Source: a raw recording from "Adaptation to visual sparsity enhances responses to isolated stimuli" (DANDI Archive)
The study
The authors use two-photon imaging of genetically targeted motion-vision neurons in the optic lobe of living, head-fixed Drosophila viewing light and dark patterns. They ask how these neurons adapt to stimulus sparsity, that is, whether contrast changes are rare and isolated or dense.

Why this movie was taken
It is one of many recordings across cell types and flies; nobody chose it for what it shows. Tm2 neurons (OFF-pathway medulla cells) express GCaMP6f (brighter = more calcium) in a 2-7-day-old female (w+; R28D05AD, UAS-GC6f; R82F12DBD/+). One optical plane, 930 nm excitation. Top: background-subtracted fluorescence. Bottom: difference from each pixel's median in this clip (grey none, white brighter, black dimmer). The clip is one minute, starting 6.7 min into a 15 min recording; clip time runs 0 to 59.69 s in 195 frames, each averaging 4 raw frames at a stated 13 frames/s (the file also gives 3). Which stimuli were shown, and when, is not recorded; nor is the scale. Averaging and smoothing blur fast or fine changes. Speckle is photon noise; paired black and white edges may be tissue motion; faint stripes may be stray stimulus light. Orientation may be rotated or mirrored; no structures are labelled.

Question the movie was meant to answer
Does Tm2 calcium change during this minute of visual stimulation and, if so, when, where and in which direction?

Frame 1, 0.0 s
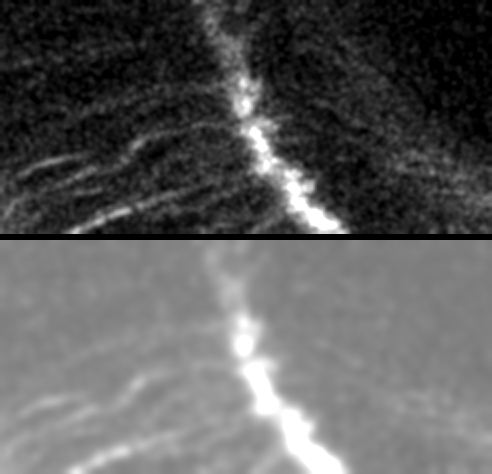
Tm2 neurons carry light-decrement signals in the fly's OFF motion pathway. Other work shows that lamina neurons, chiefly L2, excite their medulla dendrites. Their axons then deliver mostly graded signals to the lobula, where they contact direction-selective T5 cells. Each retinotopic column has one Tm2, so a row of arbors maps a strip of visual space. Darkening normally depolarises Tm2, opening calcium channels and raising GCaMP6f brightness, while brightening lowers it. The study asks how such responses adjust when contrast changes are rare or dense.

The beaded bright band is probably a layer of neighbouring Tm2 arbors. Thin axons reach it from one side, and a few fainter ones leave its far side to join a converging fibre bundle. Tm2 ends in the first lobula layers [PMC6338461], whereas Tm axons give off columnar arbors in the medulla and then leave it in chiasm bundles [PMC6797552]. A deep medulla layer therefore fits better than the lobula, although no anatomy is labelled.

Calcium in these arbors is already high as the clip opens: roughly twice the clip median at the upper end of the row and more than five times at the lower end. Several axons on both sides are raised too. Without paired dark edges, sideways motion is an unlikely cause. Many columns being active together suggests a recent widespread darkening, but the stimulus is unknown.

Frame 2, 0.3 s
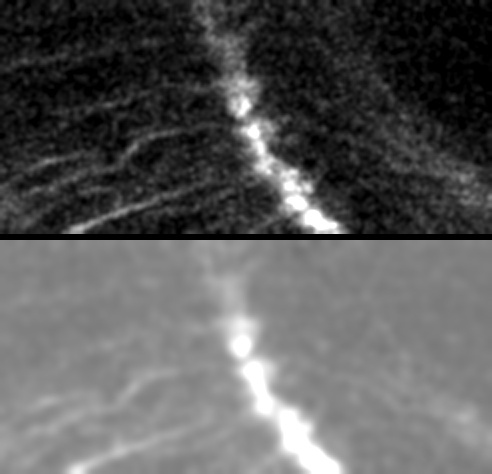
The Tm2 arbors begin to lose calcium at once, though most of the elevation remains. The row as a whole gives up about 6% of its starting excess over the clip median in this first third of a second, and the brightest axon stretches weaken as well. GCaMP6f typically loses much of its signal within a few tenths of a second once calcium entry stops. The small drop therefore suggests that the cells are still depolarised and admitting calcium, or have only just begun to clear it through pumps and exchangers. Display saturation could hide a larger fall in the brightest arbors.

Part of the change in the axons is probably tissue jitter, since they show slightly different stretches of their length. One step this small cannot establish a decline.

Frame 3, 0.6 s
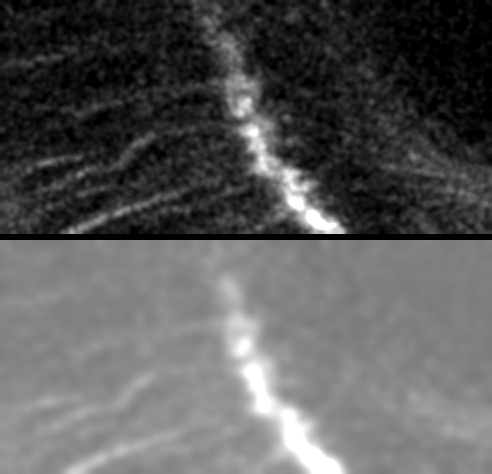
The Tm2 arbors are now clearly losing calcium: the row has given up about 14% of its starting excess. The cluster in the upper band falls most in this step, while the lower end seems nearly unchanged because many of its pixels sit at display saturation, where a similar fall would be hidden. Several axon stretches also weaken slightly. Since the band barely shifts, sideways movement explains little of the change.

In other work, Tm2 responds fairly transiently to darkening, with its depolarisation fading even when the dark persists. A gradual fall like this would fit calcium entry tapering while pumps and exchangers remove what has accumulated. Alternatively, the stimulus may have changed across the visual field these columns sample. Most arbors remain well raised, so the earlier activation has not ended.

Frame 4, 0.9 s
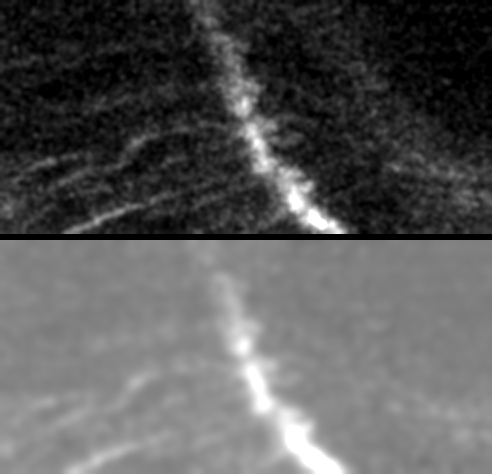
The Tm2 arbors keep losing calcium and have now given up about a fifth of their starting excess, less than a second into the clip. The upper cluster, the middle of the row and the lower end all dim in this step, and the saturated patches at the lower end shrink, but the whole row remains well above its clip median. If calcium entry had stopped at the start, GCaMP6f should by now have lost much of its signal, provided the stated frame rate is right. Continued but falling entry, partly balanced by pumps and exchangers, is therefore more likely than simple clearance. It could come from a fading response to darkening or from a stimulus that is itself fading.

The axons dim more slowly and irregularly, because the thin processes move slightly through the plane. The dimming of the broad row does not depend on such small movements.

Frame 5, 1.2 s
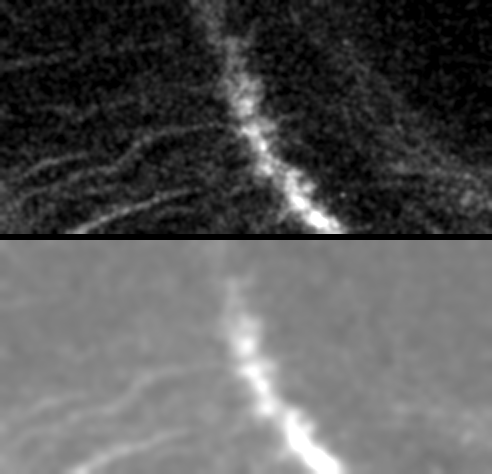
The Tm2 arbors have now lost about a quarter of their starting calcium excess. This step is small and uneven within the flicker: the lower end and part of the middle dim, while the upper cluster is unchanged or slightly brighter. The trend over the whole second is shared by all stretches of the row, so it is better read as one gradual decline than as some columns switching off while others stay depolarised.

One axon can now be followed as a continuous thin process almost to the middle of the band, which strengthens the reading that these processes supply the row. It stands well above its clip median along that length, so raised calcium is not limited to the arbors. Its brightest earlier stretch has weakened while neighbouring stretches became clearer, so the process has probably moved slightly through the plane, and the change does not show a signal travelling down the axon.

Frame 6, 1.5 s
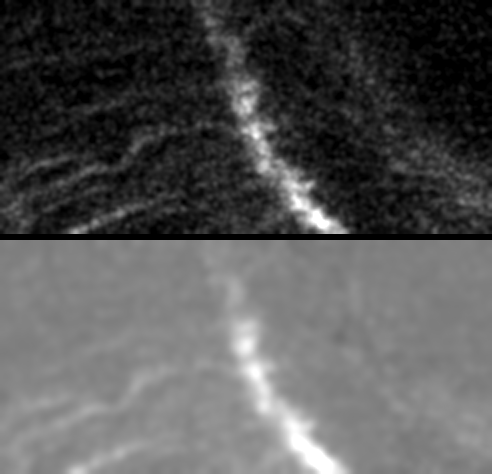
The Tm2 arbors remain calcium-loaded at 1.5 s but have lost about a third of their starting excess. The decline is seen along the whole row, including the lower end, which still looks near display saturation yet has also fallen since the start. Because the reference is each pixel's own clip median, this sustained elevation also means that these arbors spend at least half of the minute with less signal than now. The cells are therefore probably in an active phase, not at their usual level.

The lowest axon weakens along its length, and the one leading to the middle of the row looks more broken near the band but a little stronger farther back. Such mixed changes suggest slight tissue movement, so the band's narrower outline cannot be read as individual columns switching off.

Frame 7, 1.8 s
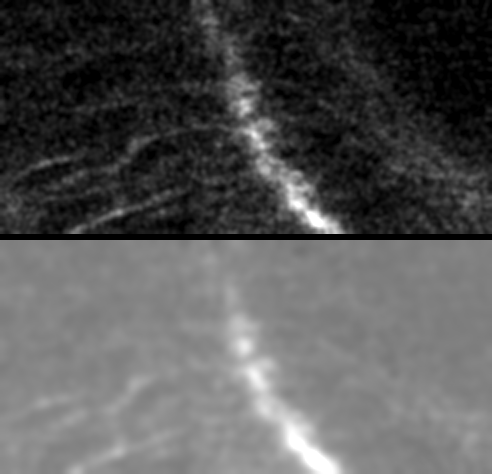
The Tm2 arbors continue to lose calcium, in this step most clearly in the upper cluster and part of the middle band, while the lower end changes little. About 60% of the starting excess remains after almost two seconds, so calcium entry is probably tapering rather than stopped. The band looks broader again in places, which supports reading the earlier narrowing as tissue movement.

The axon leading to the middle of the row can be followed right up to it, strengthening the view that it supplies the arbors. The axon is thin, so its excess looks small beside theirs, but relative to its own clip median its calcium signal is raised at least as much. The whole proximal part of these neurons is therefore loaded with calcium, as expected if depolarisation spreads passively along axon and arbors alike, not only where transmitter is released.

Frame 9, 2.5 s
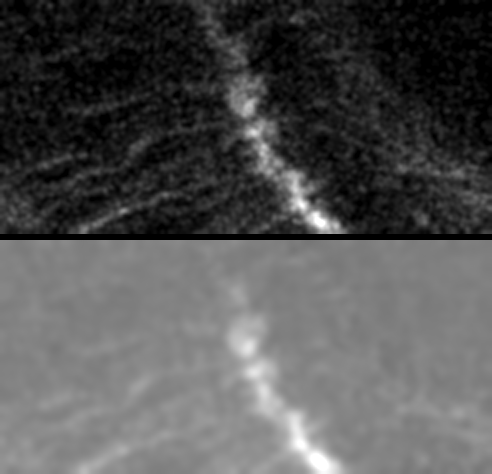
Calcium in the Tm2 arbors has now fallen to half of its starting excess. At the lower end, where near-saturated display had masked an earlier fall, the dimming becomes obvious: the saturated stretch shortens and breaks into separate beads while the middle of the row dims too. The fall is therefore probably shared by most of these columns. Nearly all arbors remain well above their clip median at 2.5 s. A half-time this long, much longer than GCaMP6f's own decay, fits calcium entry still tapering, through either adaptation in Tm2 and its inputs or a gradually changing stimulus.

The axon reaching the middle of the row fades, but a neighbouring process above it becomes clearer. The upper cluster also spreads into a rounder, more diffuse patch. These mixed changes suggest slight tissue movement, but the dimming runs along the whole row and is too large to be explained by it.

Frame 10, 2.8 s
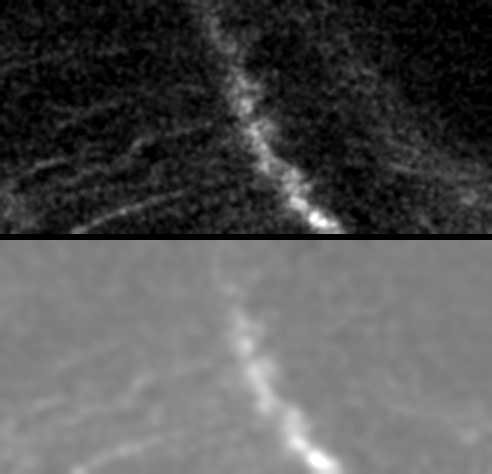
The Tm2 arbors keep just under half of their starting calcium excess, with a further fall along the whole row. It is largest in the upper cluster, and the very lowest arbors lose roughly a tenth of their excess even though they still show the largest rise. The round, diffuse patch formed by the upper cluster at 2.5 s has already narrowed again, so it was probably a brief movement of tissue through the plane, not calcium spreading among columns.

The dimming of the upper cluster is therefore partly a change of shape, but the matching fall elsewhere shows that calcium is still being lost. Entry probably remains a little below removal. The lowest axon remains raised along its length, so these cells have not returned to their usual level.

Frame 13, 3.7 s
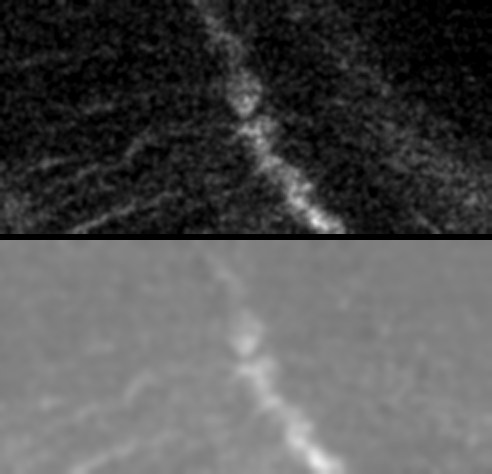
The Tm2 arbors go on losing calcium together and now hold about a third of their starting excess. At the lower end, already falling since the first seconds, the last near-saturated core shrinks step by step until only a small peak remains, and the middle of the row also stands less far above its clip median. With a similar fraction lost along most of the row, a shared cause, such as adaptation or a slowly changing stimulus, is more likely than separate columns switching off. The arbors are still clearly raised, so some calcium entry probably continues.

The upper cluster becomes round and diffuse again, separated from its neighbour by a dark gap, and the axon to the middle of the row becomes clearer and then fades. These reversals suggest small tissue movements, so they say little about calcium in single columns.

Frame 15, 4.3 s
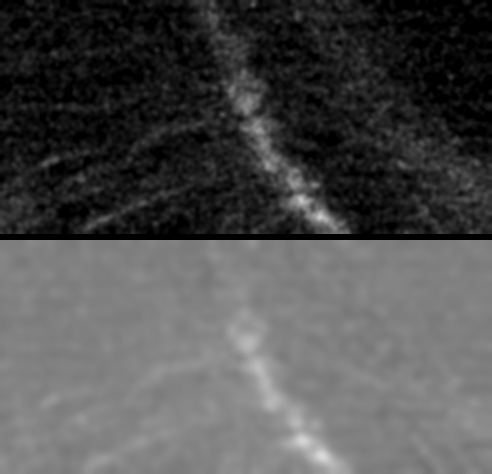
The Tm2 arbors lose more calcium, and those at the faint upper end of the band come close to their clip median, the first part of the row to do so. They remain visible in the fluorescence itself, so they have not simply left the plane. They started with the smallest rise and fall slightly faster, so they reach their median first within a decline shared along the row. The lower end dims strongly too, losing about 30% of its remaining excess, though it still keeps the largest rise. Roughly 28% of the row's starting excess is left, so most columns probably still admit some calcium.

The tissue also moves: from about 4.0 s the row, the axons and the fibre bundle begin to shift sideways together, and the axon to the middle of the row changes from a kinked process to a smooth one. The row's decline keeps its pace through this shift, so movement is not its main cause, and the axon changes do not show a travelling calcium signal.

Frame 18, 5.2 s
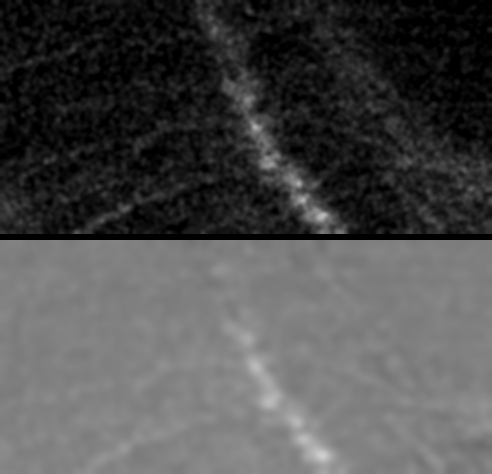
The Tm2 arbors continue their slow loss of calcium and keep about a fifth of their starting excess. The drop is clearest in the upper cluster and at the lower end, while part of the middle of the row changes little. Calcium entry probably continues at a falling level, as expected if Tm2 or its inputs are adapting, although a slowly changing stimulus would look the same.

The tissue completes a sideways shift by about 4.9 s and stays displaced. This explains why the upper cluster changes shape, why one axon fades while the lowest can be followed farther, and why the fibre bundle beyond the row shows faint streaks beside darker ones. Summed across its width, the row keeps dimming at the same pace through the shift, so its decline is a loss of calcium signal and not a product of the movement.

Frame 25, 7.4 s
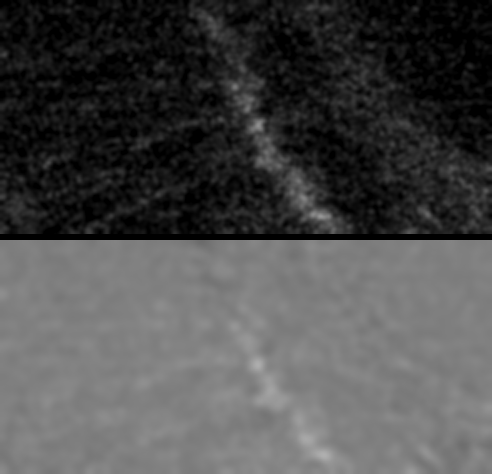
The Tm2 arbors have now lost nearly nine tenths of the calcium rise they held at the start. Over these two seconds the lower-end arbors, long the strongest, fall to a modest elevation, and the middle of the row falls with them, mostly in small steps. The band keeps its course and beads while it dims, so calcium loss explains this better than the arbors leaving the plane. The row is still above its clip median from the upper cluster down. The whole decline follows one smooth exponential course with a time constant of about 3.4 s, much slower than GCaMP6f's own decay. It therefore probably follows fading drive, from adaptation in Tm2 or its inputs, or from a gradually changing stimulus.

The lowest axon can briefly be followed into the band at 5.8 s, supporting its reading as part of the same neurons, and by 7.4 s it barely exceeds its median. Faint light and dark streaks beside the uppermost arbors suggest movement, not calcium falling below the usual level there.

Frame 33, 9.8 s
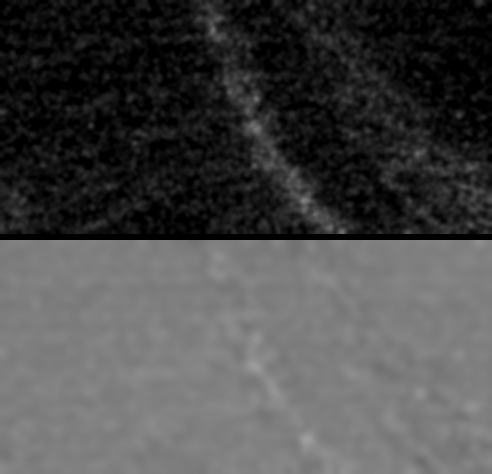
Calcium in the Tm2 arbors has now fallen close to the level they hold for much of this minute, with about 5% of the starting excess left. The lower end and the middle of the row stand only slightly above their clip median. The middle brightens for a single step at 9.5 s before dimming again, a change within the frame-to-frame variation.

The arbors still form a continuous, visible row, so the plane has not left them. The fibre bundle beyond the row has behaved selectively: its lower fibres, which lead from the most strongly active columns, lost much of their signal over the same seconds, while its upper fibres hardly changed overall. That pattern argues against bleaching or a general loss of signal and fits calcium falling along whole Tm2 axons. Calcium entry has probably settled near a level that removal can match, through adaptation or a changed stimulus. The median is not a resting level, so the cells need not be silent.

The uppermost arbors' faint rise and brief streaks beyond the band at 7.7 s probably reflect tissue movement, not renewed activity. The axons are now mostly indistinguishable from their median.

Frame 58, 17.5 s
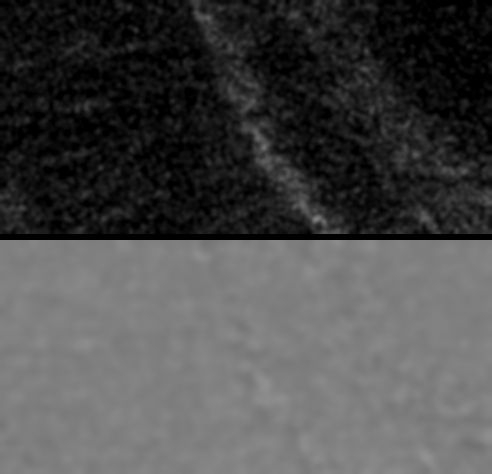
The Tm2 arbors finish their slow calcium decline and settle near their clip median. The middle of the row and a small peak near the lower end are still slightly raised at 11.1 s, and by 15 to 17.5 s about 2% of the starting excess remains. Most of the fall came in the first seven or so seconds and the rest is a shallow tail, as expected if calcium entry approaches a steady level that removal can match. The arbors do not dip clearly below their median, so there is no sign of the inhibition that brightening might bring.

The row stays visible and beaded, but densely packed arbors full of GCaMP6f would remain faintly fluorescent even at resting calcium, so this does not show tonic activity. No renewed rise shared by the row appears at any moment in this interval. Whether the stimulus stopped, became sparse, or continued while the cells adapted cannot be told.

The small streak beyond the lower arbors comes and goes beside a darker edge, as the tissue drifts back from its displaced position.

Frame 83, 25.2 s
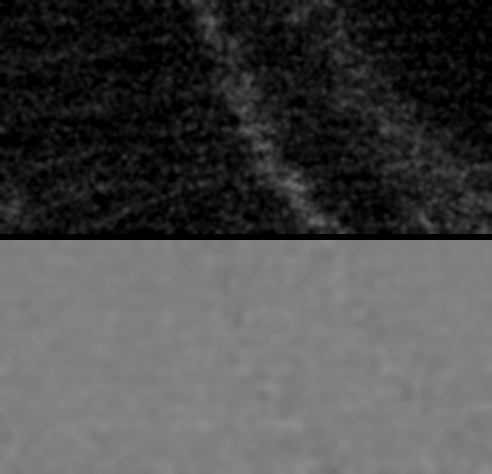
The Tm2 arbors hold a steady calcium level over these eight seconds, with entry and removal probably in balance. The row stays close to its clip median from end to end. The small patches in the middle that brighten at 20.0 and 21.5 s, and the dark spot there at 22.8 s, do not last and are no larger than the flicker elsewhere, so they are not evidence of single columns responding.

This plateau supports reading the opening seconds as an active phase that decayed to a baseline, and it makes continuous bleaching a less likely cause of that decline, since bleaching would normally carry on. The successive quarter-second averages leave no gaps, so a brief rise shared by the row would show if it exceeded about 15%. Either the visual drive is now weak or constant, or any responses are very small or limited to single columns, where photon noise is too large to exclude them.

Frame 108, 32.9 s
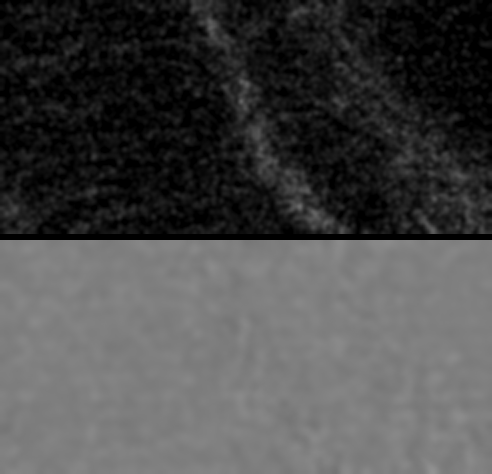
The Tm2 arbors stay at their steady, low calcium level, with no sign of a new response. The row remains close to its clip median throughout. At 30.5 s, paired light and dark edges run along the band and a small bright spot appears in the uppermost arbors. The tissue has shifted sideways slightly, and the edges have largely faded by 31.7 s. The faint rise in the uppermost arbors at 27.7 s is similarly brief, and the row's largest excursion, at 29.5 s, is only about 8% and lasts one step.

The plateau has now lasted about 15 s, so calcium entry and removal probably remain balanced. In two other flies of the same study, Tm2 arbors rose two- to four-fold over the whole row several times a minute. Nothing like that happens here, so these arbors are not being driven strongly together. Stable calcium does not distinguish an unchanging scene from cells that have adapted to a continuing stimulus, and weak responses in single columns would be lost in the noise.

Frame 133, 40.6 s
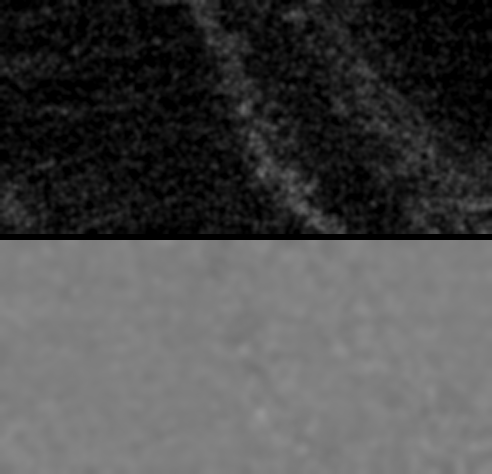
The Tm2 arbors stay on their low, steady calcium plateau, and no column shows a lasting response between 32.9 and 40.6 s. The small bright spot at the lower mid-band edge and the darker patch above it at 40.6 s are no larger than the flicker elsewhere, and the speck beyond the band at 34.2 s is probably photon noise.

The plateau fills so much of this minute that it largely sets the clip median, so the match to the median is partly built in. The more telling point is its flatness: for about 23 s the row's mean brightness has stayed within a few per cent, without bleaching or a shared disturbance. A slow drift is hidden in that mean: part of the middle of the row has dimmed by about a tenth while the fibre bundle beyond it has brightened slightly. Opposite changes this gradual suggest that the plane is creeping through the tissue, although a small local change in calcium cannot be excluded. If a response as large and slow as the opening one had recurred, it would have been unmistakable.

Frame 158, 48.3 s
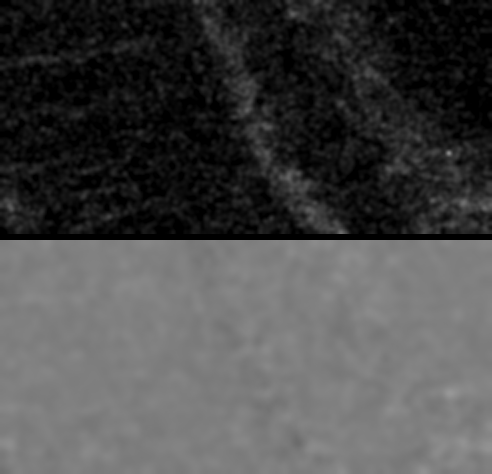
The Tm2 arbors remain on their low calcium plateau, now about 31 s long, with no lasting rise or fall in any column. The row stays close to its clip median, and the dark spots at its lower end at 41.8 and 48.3 s are small, separated by frames without them, and no larger than the usual flicker. Several axons can still be followed faintly at 48.3 s, so these processes have not left the plane. The uppermost one is even slightly clearer than before, without any matching rise in the arbors it meets.

The fibre bundle beyond the row also continues to brighten slowly, in patches that change place, while part of the middle of the row dims a little. A slow creep of the imaging plane explains these opposite trends better than a response. The stability shows that no strong response shared by these columns occurred, while small responses in single columns would be lost in the noise.

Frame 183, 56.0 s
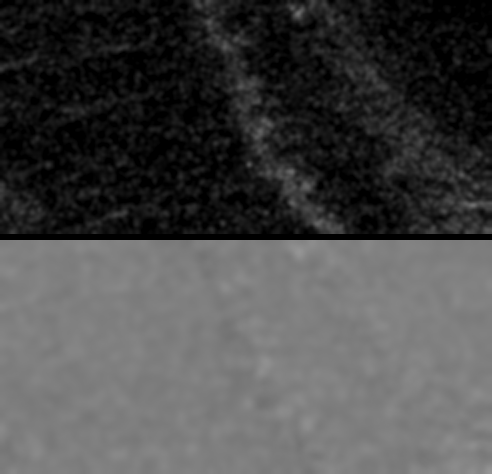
The Tm2 arbors stay on their low calcium plateau, now almost 39 s long, and no column shows a lasting response. The thin dark line beside the lower arbors at 49.5 s, and the light and dark edges along the axon-facing side of the band at 50.8 and 53.5 s, are brief and follow the band's outline, so the tissue has probably shifted slightly sideways. The slightly lighter mid-band beads at 56.0 s also lie beside darker patches and barely exceed the usual flicker, so they are not good evidence of renewed calcium entry.

This flatness argues against strong, shared responses in these arbors, not against a strong visual stimulus: well-adapted cells might respond little to a dense stimulus. Weak or absent stimulation would look the same. Sparse events confined to one or two columns could still evoke small responses that the noise hides.

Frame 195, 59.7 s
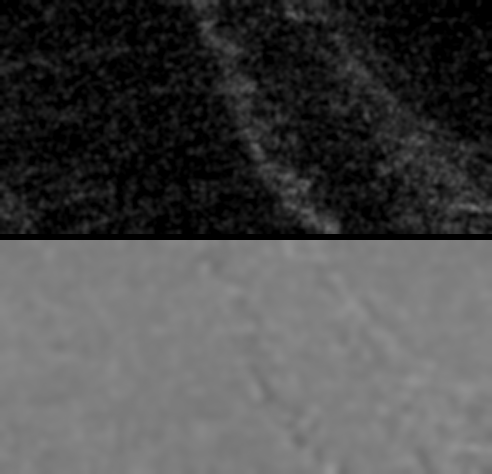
The Tm2 arbors end the minute on the same low calcium plateau, now about 42 s long, with no renewed response. At 59.1 and 59.7 s thin dark lines appear along the lower half of the band, paired in places with lighter edges, and similar pairs follow the fibre bundle beyond it. The row and the bundle shift sideways together, so this is tissue movement, not arbors losing calcium. The axons also become harder to follow in the last frame, probably for the same reason.

Across the clip, the one clear calcium change is the opening elevation, shared by most of the row and strongest at its lower end. It halved by about 2.5 s, had mostly gone by seven seconds and tailed off by about 15 s. Its rise came before the clip, so its trigger is unseen. The smooth, slow decline probably reflects fading drive or adaptation; the sideways shift near 4 s did not disturb its course. Without the stimulus record, the later quiet cannot be assigned to adaptation, sparse stimulation or none.

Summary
Tm2 neurons carry darkening signals from the medulla to the lobula, one per retinotopic column; in other work, their graded signals excite T5 motion detectors. The beaded band is probably a row of Tm2 arbors in a deep medulla layer. Axons enter it from one side and leave on the other to join a fibre bundle, probably toward the lobula; Tm2 axons would end in the outer lobula [PMC6338461], not pass through it. Nothing is labelled.

The movie opens with calcium already high along most of the row, strongest at its lower end, and in several axons on both sides. The excess falls smoothly: two thirds remain at 1.5 s, half at 2.5 s, about 28% at 4.3 s, 11% at 7.4 s and 2% by 15 s. One exponential with a time constant of about 3.4 s describes it. The row's mean then stays flat until 59.7 s, apart from small shifts and slow, opposite local drifts that suggest plane creep. The fall is much slower than GCaMP6f's decay, so calcium entry probably tapered through adaptation in Tm2 or its inputs, or because the stimulus faded. If the file's other frame rate were right, all these times would be about four times longer.

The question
The movie answers this partly. Tm2 calcium does change: it falls from an initial elevation, mostly between 0 and 7.4 s, with a tail to about 15 s. The fall spans most of the row and is largest at the lower end; axons and the lower bundle fibres dim too. The frames at 0.0, 1.5 and 4.3 s show it, and 25.2 s shows the plateau. A whole-tissue shift near 4 s does not disturb the course, and the paired edges at 59.7 s are movement. No later rise shared by the row exceeds about 8%, whereas Tm2 arbors in two other flies of the study rose two- to four-fold repeatedly. Small responses in single columns could be hidden by noise. The elevation began before the clip, so its onset and trigger are unseen. Without stimulus times, neither the fall nor the later quiet can be assigned to adaptation, sparse stimulation or no stimulus.

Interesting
1. Most arbors lose calcium together with nearly the same time constant. This could reflect slow adaptation, a widespread stimulus ending, or lingering calcium. In one other fly, Tm2 rises mostly halved within about a second, so this decline is unusually slow by comparison. I am sure of the fall but unsure of its cause. Aligning it with the stimulus log and imaging L2 and Tm2 voltage would separate these.

2. The opening rise is graded along the row: about twice the later level at the upper end, nearly six times at the lower end. The later level itself differs less than two-fold, so indicator amount alone explains the gradient poorly. The columns may have received different stimulation or differ in gain. Mapping receptive fields, then applying full-field darkening, would test this.

3. The fibre bundle beyond the row carries the same gradient: its lower fibres dim with the row while its upper fibres hardly change overall. They are probably the onward axons of these same neurons. Tracing single labelled Tm2 cells, with anatomical staining of this driver, would confirm it.

